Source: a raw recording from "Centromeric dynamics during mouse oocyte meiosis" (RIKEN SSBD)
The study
The collection covers SUMO, PIAS ligases, Sgo2 and PP2A at centromeres, and centromeric cohesion, in mouse oocytes.

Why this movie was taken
It is one of several recordings of oocytes expressing mNeonGreen-PIAS(dn)-Rec8f-CENP-C, a dominant-negative PIAS tethered to kinetochores through what is, by its name, a cleavable Rec8 fragment. Companion recordings use a version named non-cleavable (nc). Left panel: fluorescence, with the fusion in green and chromosomes (H2B-mCherry) in magenta, as a maximum projection of 10 planes 2.6 µm apart, so depth is lost. Right panel: transmitted light, middle plane only. Scale 0.119 µm per pixel, each panel 30 µm wide; 147 frames about 6.02 min apart, 0 to 879 min. The meiotic stage at the first frame is not recorded, and no treatment time is given. Jumps of the whole field are probably the microscope re-centring on the chromosomes. Images are smoothed, gamma 0.8, with one fixed contrast per channel, so a weak channel may show mostly background; bleaching is uncorrected. The movie was not chosen for what it shows and may be uneventful.

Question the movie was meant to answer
Where is the fusion protein over time, and how do the chromosomes behave in an oocyte expressing it?

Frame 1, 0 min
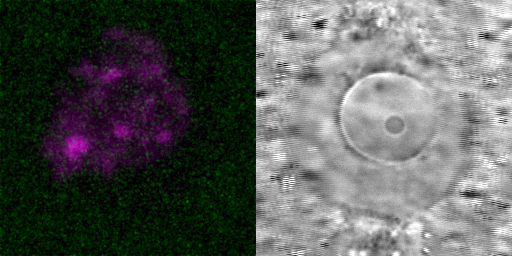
This mouse oocyte is still in prophase I arrest, with its germinal vesicle intact. By size, the smooth sphere about 11 µm across is probably the nucleolus, with a small vacuole inside. The fainter, clear zone around it, roughly 20 µm wide, would be the nucleus, bordered by granular cytoplasm. H2B-mCherry shows decondensed chromatin draped over and around the nucleolus, with a few bright clumps that are probably clustered pericentromeric heterochromatin. This suggests the surrounded-nucleolus arrangement of competent, fully grown oocytes, though the projection cannot prove it.

When arrest lifts, CDK1 normally dissolves the envelope, bivalents condense, and a spindle aligns them. Separase then cleaves Rec8 along the arms at anaphase I, while Sgo2–PP2A protects centromeric Rec8 so that sister chromatids stay paired until meiosis II.

The fusion's CENP-C part should dock it at kinetochores, where dominant-negative PIAS should interfere with local SUMO ligation. If the Rec8 linker works as its name implies, separase cutting would release mNeonGreen-PIAS(dn), so lost kinetochore signal could also report local cleavage.

For now mNeonGreen shows only speckle, inside and outside the nucleus, with no clear kinetochore foci. The protein may be scarce or too dispersed to detect, so its absence is not established.

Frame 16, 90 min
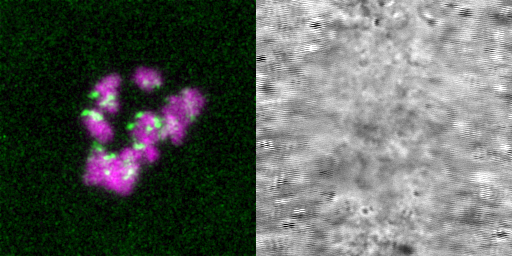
The oocyte has left prophase arrest and undergone germinal vesicle breakdown. Nucleus and nucleolus persist through 60 min and are gone by 66, when cytoplasm fills the site; the sphere's disappearance with the envelope supports calling it the nucleolus. Condensation begins earlier: by 60 min H2B-mCherry marks brighter strands, then chromatin contracts into a compact mass by 66 and by 90 min separates into discrete clumps. There are fewer clumps than the expected 20 bivalents, so several probably overlap or remain associated. Rising CDK1 activity would explain both steps.

The fusion docks only after breakdown. Up to 60 min its diffuse signal is about half as strong over the nucleus as in the surrounding cytoplasm, and by 66 it is nearly even, still without foci. mNeonGreen-PIAS(dn) foci appear on the chromosomes at 72 min, faintly, and are much brighter by 84–90, many at chromosome edges or ends, as expected for kinetochores of telocentric mouse chromosomes. Breakdown has therefore probably given cytoplasmic fusion access to kinetochores; continued translation, or better CENP-C docking in M phase, could also contribute. Compaction alone is unlikely, since the foci brighten after the chromatin has contracted. There is no sign of alignment yet.

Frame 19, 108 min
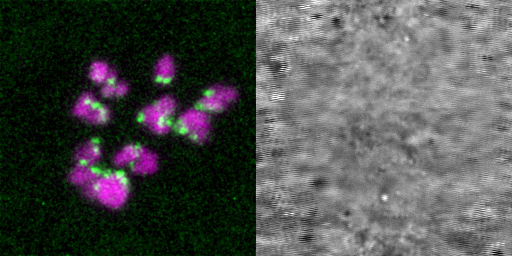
The oocyte is in early prometaphase I, and its chromosomes are dispersing before any alignment. H2B-mCherry clumps that touched at 90 min separate steadily, and their overall width grows from about 14 to 20 µm; several still hold more than one bivalent, especially the large cluster at one edge.

Many mNeonGreen-PIAS(dn) foci now lie on the sides of the clumps facing the group's interior, with chromosome arms pointing outward. In other mouse oocytes, a microtubule ball grows from many organizing centres after envelope breakdown and pushes chromosomes to its surface, which would probably explain this spread. Microtubules are unlabelled here, so the inward-facing kinetochores could also be partly left over from centromeres grouped around the nucleolus.

The fusion stays at kinetochores with no sustained loss, as expected while separase is inhibited. Individual foci vary between time points, probably because widely spaced planes miss some, so a single fading focus would not indicate cleavage.

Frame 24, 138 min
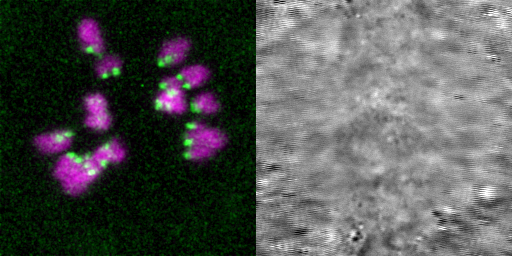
The oocyte is still in prometaphase I, and its chromosomes are clearing a central space. The H2B-mCherry group widens from about 20 to 23 µm. A central clump moves out to join the group on one side, another closes up to the large cluster, and a clump splits in two by 126 min, so individualization continues. The large cluster stays compact.

mNeonGreen-PIAS(dn) foci now line the inner edges of most clumps, with arms outward. Orientation sharpening as chromosomes move apart makes mere leftover nucleolar grouping less likely and favours a growing microtubule ball. In other mouse oocytes, chromosomes next form a belt around the young spindle; this open, uneven ring could be its start, but projection hides the third dimension.

A few small bodies, possibly single bivalents, carry two foci on the same inward side, suggesting they are not yet stretched between poles. One chromosome loses clear foci by 138 min while its neighbours stay bright, more likely from a depth change or tilt than from cleavage.

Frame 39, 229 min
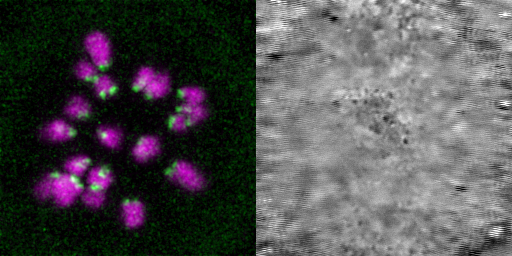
The oocyte remains in prometaphase I, and its bivalents are now mainly separating and rearranging rather than spreading further. The H2B-mCherry group stays about 20–23 µm across, but the clumps resolve into many compact bodies, some probably single bivalents. Two bodies leave one cluster for the interior by 169–181 min, and others break from the large cluster, which loosens around 199 min without fully dispersing.

By 229 min two bodies lie inside the ring, with mNeonGreen-PIAS(dn) signal over their chromatin, while peripheral ones keep inward-facing foci. Chromosomes scattered over a rounded microtubule ball would probably look like this in projection, which weakens my earlier reading of a forming belt. Granules gather within the group, perhaps vesicles or organizing-centre material.

Paired foci on one side still argue against stable biorientation. In other mouse oocytes this stage takes hours, so a delay cannot be called. Fusion persists at kinetochores; the slightly weaker foci could reflect bleaching or depth, and show no wholesale cleavage.

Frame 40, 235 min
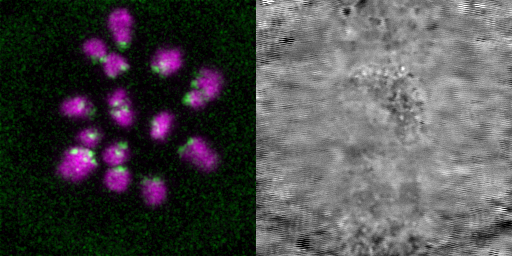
One bivalent has apparently left the periphery and moved inward, while most others keep their relative places, so prometaphase I rearrangement continues chromosome by chromosome. Allowing for the shift of the whole field, this H2B-mCherry body travels roughly 3 µm in one 6-min interval and ends against one of the two interior bodies. In other mouse oocytes, such steps come from kinetochores or arms sliding along microtubules driven by motors, which is probably the cause here, although unlabelled microtubules and lost depth leave the route uncertain.

mNeonGreen-PIAS(dn) foci now cluster where the two bodies meet, with chromatin extending away on either side. A stretched, bioriented bivalent should instead carry kinetochores at its outer ends, so this is more likely two bivalents side by side or overlapping in depth. Near the large cluster, two overlapping bodies also separate, each keeping foci on its inward side.

The granules remain within the chromosome group. Kinetochore fusion persists, with no alignment or general sign of cleavage.

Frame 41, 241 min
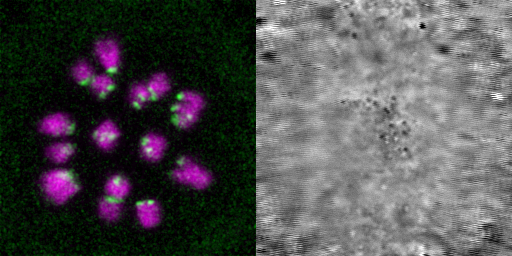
The oocyte is still in prometaphase I, and individual bivalents keep changing places within a group whose size holds at about 20–23 µm. The interior pair is now a single body, while a second H2B-mCherry body sits beside a peripheral clump. Either one bivalent crossed roughly 5 µm in 6 min, as motor-driven transport along unlabelled microtubules might allow, or the interior pair now overlaps in depth while the peripheral clump resolved into two. The inward move I reported at 235 min may therefore have been transient, or partly an overlap effect.

Near the large cluster, two small bodies shift about 2 µm away from the interior or the cluster, so the ring there opens further.

Bodies along the ring mostly keep mNeonGreen-PIAS(dn) foci facing inward, still without biorientation. The large cluster's foci fade as others sharpen and the central granules reverse contrast, which points to a focus shift rather than cleavage.

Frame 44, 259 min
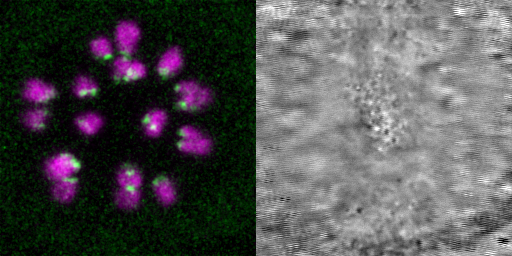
The oocyte remains in prometaphase I, still sorting out individual bivalents. The single interior H2B-mCherry body from 241 min elongates and resolves into two by 253 min, and one then moves toward the periphery. This favours the overlap explanation at 241 min over a 5 µm crossing.

Another bivalent leaves its peripheral partner by 247 min and slides to the neighbouring trio by 259, probably carried along unlabelled microtubules. The bulkiest body also splits, so about 15 distinguishable bodies become about 17, closer to the expected 20 bivalents, while the group stays about 20–23 µm across.

The freed body near the periphery shows two mNeonGreen-PIAS(dn) foci on its inward side, as do several neighbours, so its homologous kinetochores are probably not yet pulled toward opposite poles. Foci dim and return on the same bodies as the central granules flip contrast, consistent with focus changes. The fusion thus stays at kinetochores without evident cleavage, and no plate is forming.

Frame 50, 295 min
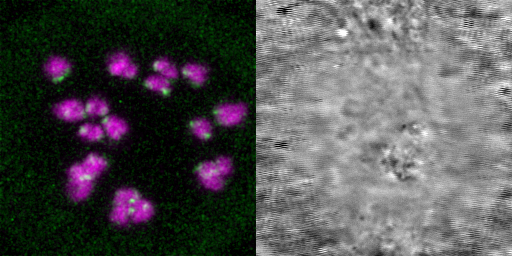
The oocyte is still in prometaphase I, but its bivalents are leaving the middle and settling around an open ring. One interior H2B-mCherry body joins the periphery by 271 min; the other gathers with three neighbours by 295 min. A filled shell of chromosomes should project some bodies over the centre, so this revives the prometaphase-belt reading I weakened at 229 min, perhaps viewed near the spindle axis.

One bivalent departs inward: between 271 and 277 min it narrows toward a leading mNeonGreen-PIAS(dn) focus, as if a kinetochore were pulled along microtubules with its arms trailing. At 283 min a faint, drawn-out body nearby is probably the same bivalent, moving between planes or briefly stretched; I cannot identify it afterward.

Many foci still face inward and no compact plate exists, so stable biorientation is not evident. Foci look weaker at 295 min but remain on most bodies, which fits depth or bleaching better than wholesale cleavage.

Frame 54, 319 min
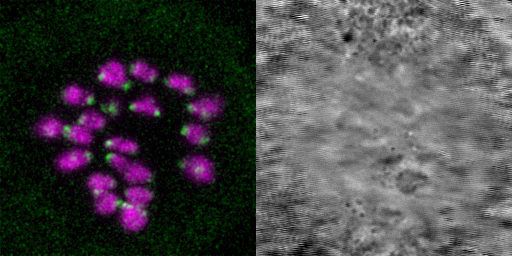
The oocyte is still in prometaphase I, but its bivalents are now almost fully individualized, and a few look stretched. The H2B-mCherry clusters loosen until roughly 19–20 bodies can be told apart, close to the expected 20 bivalents, while the group narrows slightly from about 24 to 22 µm.

Several bivalents move back inside the ring or rise into the imaged planes, starting with faint or smeared bodies at 301 and 307 min. By 313 min some elongated bodies lie there, so the open ring at 295 min was transient and gives the belt reading only weak support.

One interior bivalent at 313 min, and another near the far rim at 319, carry mNeonGreen-PIAS(dn) foci at opposite ends. This is the clearest hint so far of homologous kinetochores being pulled apart, perhaps toward biorientation, though it may not last. Other bivalents keep foci on one side, and no plate exists.

Foci sharpen again by 307 min, so their weakness at 295 was not cleavage; the fusion remains at kinetochores.

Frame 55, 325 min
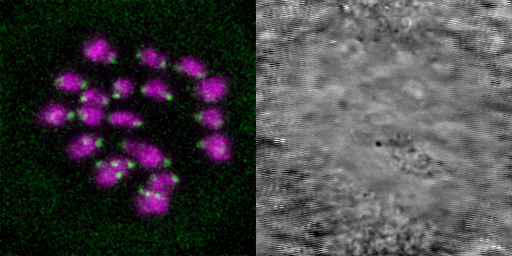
The oocyte is still in prometaphase I, with most of its bivalents changing orientation one by one, although the few stretched ones now tilt along a similar axis. That is a first, weak hint that the unlabelled spindle is becoming bipolar. One interior bivalent keeps mNeonGreen-PIAS(dn) foci at opposite ends, and an elongated body about 5 µm long now also has a focus at each end. I saw it as two touching bodies at 319 min, so it may be one stretched bivalent or still an overlapping pair. Opposed homologous kinetochores could be under tension in both. By contrast, the rim body with opposite foci at 319 min has nearly lost its outer one, so orientation there is unstable or the kinetochore left the imaged planes.

After allowing for the field shift, one peripheral bivalent moves about 3 µm outward, its clear focus facing inward, as microtubule-based transport could cause. Two other bodies merge into one outline with four foci, as expected of two overlapping bivalents. The fusion persists at kinetochores, with no plate or evident cleavage.

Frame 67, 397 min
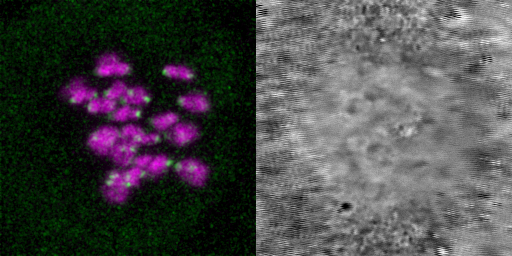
The oocyte is still in prometaphase I, but its bivalents now share an orientation, probably as the unlabelled spindle becomes bipolar. By 343–355 min several H2B-mCherry bodies are narrow and elongated along roughly the same axis, with mNeonGreen-PIAS(dn) foci at both ends. One near the rim keeps this form through 397 min, longer than the earlier hints, as expected if homologous kinetochores are pulled toward opposite poles while arm cohesion resists. In other mouse oocytes, lengthening of an initially spherical spindle stretches bivalents in this way (PMC12457643). Other bivalents remain rounded or tilted, so biorientation is partial.

The chromosomes also move inward, closing the central space. Their group ends about 18 µm across, down from 22, although it briefly lengthens along the shared axis around 373 min. Bodies crowd and overlap, but remain too scattered along that axis to form a plate.

The 5-µm body at 325 min broadens into two lobes by 331, favouring overlap over one stretched bivalent. Foci vary with depth but persist, without evident fusion cleavage or homolog separation.

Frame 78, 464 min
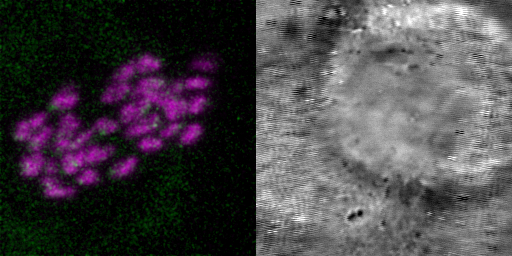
The oocyte has entered anaphase I, with its homologs probably separating. Until 452 min most bivalents lie parallel, many with mNeonGreen-PIAS(dn) foci at opposite ends, as expected of biorientation, while their common axis slowly turns and an outlying bivalent returns. They never form a tight plate. At 458 min the group resolves into more and smaller bodies, and several at its two ends carry foci on their outer sides, so kinetochores are probably already leading homologs poleward. By 464 min about 30 bodies lie in two groups centred roughly 12 µm apart, with some between. Separase has probably cut arm Rec8. Overlap prevents counting 20 dyads per group or excluding premature sister separation.

The foci dim in steps from about 427 min and by 464 keep roughly a third of their 421-min contrast; weak ones remain in both groups. Cutting of the Rec8 linker fits the last step: in two companion oocytes the cleavable fusion fell to a third or less within 12 min of anaphase I, whereas the non-cleavable one stayed visible into it. Here, however, dimming begins before separation, and chromosomes and cytoplasm also look dimmer at 464, so bleaching, depth and motion contribute. A rounded, granule-poor zone in transmitted light may reflect the spindle or a cortical bulge, but shows no pinched-off polar body.

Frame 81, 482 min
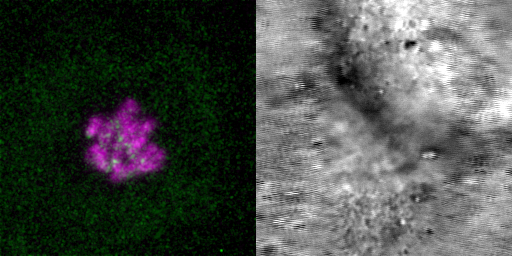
The oocyte has moved past the two-group stage of anaphase I, and one chromosome set is now drawing together, as expected in telophase I. This H2B-mCherry group shrinks steadily from about 12 µm across at 470 min to about 10 by 482, and its bodies merge at their edges. The spindle pole is probably gathering them, although rotation toward the viewer could add to the overlap. The sister set appears at 470 min only as faint bodies about 15–19 µm away, then leaves the view. It has probably moved out of the imaged planes, perhaps toward a polar body. A curved border near the remaining set could be cortex or a furrow, but extrusion is not shown, nor is which set stays in the oocyte.

mNeonGreen-PIAS(dn) foci persist inside the group and even stand out more at 482 than at 464–470 min, so kinetochore loss is incomplete and part of the drop was probably depth or motion. Sgo2–PP2A protection or inefficient cutting could spare some linkers, while crowding could concentrate the remaining signal. Diffuse signal around the group, low at 464–470, only returns to its level before anaphase, so it gives no evidence of released fusion.

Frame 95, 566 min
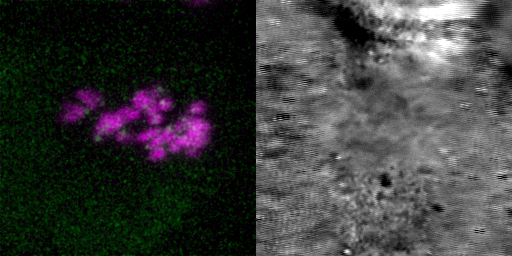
The oocyte has probably passed from telophase I into prometaphase II, its retained chromosomes packing tightly and then scattering again. The H2B-mCherry group shrinks from about 10 µm to a rounded mass about 7–8 µm across by 494 min and stays compact through 524, supporting real gathering at 482. It loosens at 536, breaks into clumps by 548–554 and spans about 18 µm at 566. In other mouse oocytes, CDK1 activity recovers without an interphase nucleus and a new spindle forms; microtubules are probably spreading these chromosomes. Two small bodies detached at 554 min could be dyads or single chromatids, so centromeric cohesion cannot be judged.

Another chromatin patch reappears about 16 µm away from 536 min, probably the sister set in a polar body, though closure is not shown.

mNeonGreen-PIAS(dn) foci sharpen while the chromosomes are packed and by 536–542 min stand out nearly as clearly as before anaphase, then fall to about a third of that as the set scatters. Companion oocytes show a similar rise in the packed set with either the cleavable or the non-cleavable version, so crowded kinetochores are its likeliest cause. Spared linkers, or uncut and new fusion docking once separase is inhibited again, could supply the protein.

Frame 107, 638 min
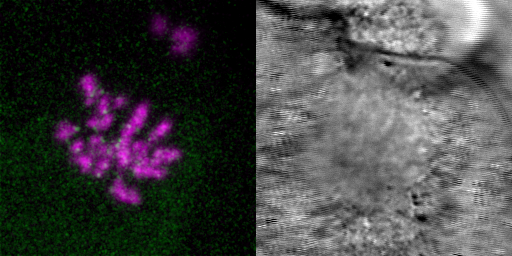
The retained chromosomes are probably in prometaphase II, individualizing and being drawn together by the new spindle without forming a plate. By 578 min the H2B-mCherry clumps resolve into separate rods, many roughly parallel, scattered over about 25 µm. Outliers then rejoin and the group narrows to about 17 µm by 602 and stays there. A granule-poor zone around them probably marks the unlabelled spindle. By 638 several rods on one side point arms outward with faint mNeonGreen-PIAS(dn) foci toward the interior, so kinetochores may be attaching before stable alignment.

Roughly 16–20 bodies are visible, closer to 20 dyads than 40 chromatids; this argues against wholesale cohesion loss, though overlap and a few small bodies leave individual loss possible.

A sharp border now divides the oocyte from a granular body, with two chromatin patches beyond it, which strengthens the polar-body reading. Kinetochore foci remain far weaker than in meiosis I. Companion oocytes with the non-cleavable fusion also show faint foci at this stage, so their weakness alone does not show cleavage; bleaching or less docking in meiosis II could explain it.

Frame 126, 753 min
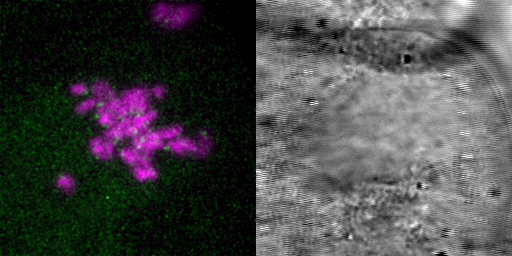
The oocyte remains in a prolonged prometaphase II-like state, gathering most chromosomes while repeatedly losing hold of others. Between 698 and 735 min many H2B-mCherry rods lie side by side in a crowded, slanted band about 15 by 8 µm, perhaps an attempted metaphase II plate within the granule-poor spindle zone. By 753 the group is irregular again, about 18 µm across. Bodies at its edges change throughout, which suggests unstable attachments or incomplete congression, with some probably also crossing imaged planes.

One very small body, under 2 µm across, stays apart on the polar-body side from about 656 to 710 min, then can no longer be told from its neighbours. On the opposite side bodies leave and rejoin until about 698, after which one about 2 µm across stays apart through 753. Either could be a single chromatid released by lost centromeric cohesion, or a dyad seen end-on; crowding prevents counting. In other mouse oocytes a plate usually forms sooner after polar body extrusion, so disrupted kinetochore SUMOylation might contribute, but imaging stress is also possible.

Weak mNeonGreen-PIAS(dn) foci persist without recovering meiosis I brightness. No second two-group separation indicates anaphase II.

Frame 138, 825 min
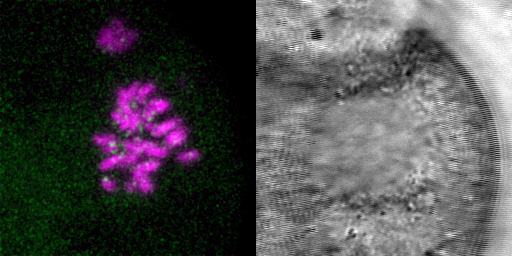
The retained chromosomes gather into a more ordered, metaphase II-like group, although the alignment is not stable. The main H2B-mCherry group narrows from about 17 µm to a mass about 13 by 10 µm at 789 min. The small body that had stayed apart since about 698 min closes on the group between 777 and 789 min and joins it by 801. Others take longer: one remains apart at 801 and another at 807, and none is detached at 813. Attachment therefore seems slow rather than absent.

At 801–813 min many parallel rods form two rough tiers, with many weak mNeonGreen-PIAS(dn) foci between them. Arms thus point outward from central kinetochores, opposite to anaphase II, where kinetochores should lead. By 825 min gaps open between clumps and a body juts from one side, so the plate may be loosening or tilting on the unlabelled spindle.

The recaptured body could still be a dyad or a chromatid. The probable polar-body chromatin stays compact and unresolved. The fusion persists weakly at kinetochores, without recovering its meiosis I brightness.

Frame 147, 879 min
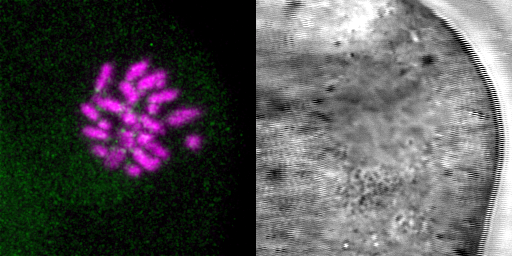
The retained chromosomes end the recording in a radial rosette, most simply a loose metaphase II plate turning to face the viewer. From 843 min the two tiers give way to H2B-mCherry rods radiating outward, while the group stays rounded, about 13–14 µm across. Weak mNeonGreen-PIAS(dn) foci lie mostly inside, some at inward rod tips. The granule-poor zone also becomes smaller and rounder, as an end-on spindle would look, though a changed focal plane could contribute; the polar-body chromatin leaves view too. This favours tilting over the loosening I considered at 825 min. A monopolar or poorly focused spindle could also gather kinetochores centrally, and unlabelled microtubules prevent a choice.

About 20–23 bodies are visible, near 20 dyads, without anaphase II, as expected of an unfertilized egg's metaphase II arrest. One small body, possibly a chromatid or an end-on dyad, stays at the edge, sometimes nearer and sometimes apart, so alignment remains incomplete. Kinetochore fusion stays weak to the end, with no recovery to meiosis I brightness.

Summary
A meiotic oocyte must separate homologs while keeping sister chromatids joined. This one begins in prophase I arrest (0 min) and loses its nucleus and nucleolus between 60 and 66 min. Its bivalents condense, then disperse around a central space with kinetochores inward, probably over a growing microtubule ball (microtubules are unlabelled). Bivalents individualize and reposition singly until about 319 min. By 343–355 min several share an axis, often with kinetochores at opposite ends, suggesting partial biorientation without a tight plate.

At 458–464 min the chromosomes enter anaphase I, probably as separase cuts arm Rec8. The retained set compacts (494–524 min), scatters by 566 without visible nuclear re-formation, and resolves into rods. A bordered granular body with chromatin by 638 min supports polar-body extrusion. Congression is slow: two rough tiers form at 801–813 min, then a rosette by 879, perhaps a tilted metaphase II plate. No anaphase II is seen.

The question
Partly answered. Diffuse mNeonGreen-PIAS(dn) is weaker over the intact nucleus than in cytoplasm; foci appear only after breakdown (72 min) and are bright at probable kinetochores by 90. They dim gradually (to about 60% by 313–421 min), then in steps from 427, reaching about a third of the 421-min contrast at 464. They sharpen briefly in the packed set (536–542) and stay weak to 879. In two companion oocytes the cleavable fusion drops sharply at anaphase I, while in three the non-cleavable one persists into it, which supports linker cutting. In this oocyte the drop is more gradual and incomplete, and faint meiosis II foci occur with both versions, so loss here is not proof of cleavage.

Chromosomes individualize, reach anaphase I without a tight plate, and later align slowly and incompletely (566–879 min). About 20–23 late bodies argue against wholesale sister separation, but individual losses cannot be excluded. Without oocytes lacking the fusion, none of this can be assigned to PIAS inhibition.

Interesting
1. Anaphase I starts without a tight plate, about 6.5 hours after nuclear breakdown. The checkpoint may tolerate a few misaligned bivalents, as other work on mouse oocytes indicates (PMC3898714), or altered SUMOylation may weaken attachment or signalling. The observation is fairly sure, the cause unknown. Compare oocytes without the fusion, with labelled microtubules and Mad2.

2. Foci dim before visible separation, yet a weak remainder persists. Bleaching probably explains much of the slow decline, which the non-cleavable fusion shares; cutting may add the step at anaphase I, with protected, uncut or newly made fusion remaining. Confidence is moderate for a cleavage contribution, low for its size here. Image a separase sensor with dense z-sections, normalize both fusions to a second kinetochore marker, and add Sgo2 depletion.

3. Small bodies keep apart in meiosis II: a very small one from about 656 to 710 min, another from about 698 that joins by 801, and one at the edge at 879. Each could be a single chromatid from local cohesion loss, or an end-on dyad; they cannot be linked to one another. Confidence in a chromatid is low. Count kinetochores per body in chromosome spreads and track chromosomes in 3D.

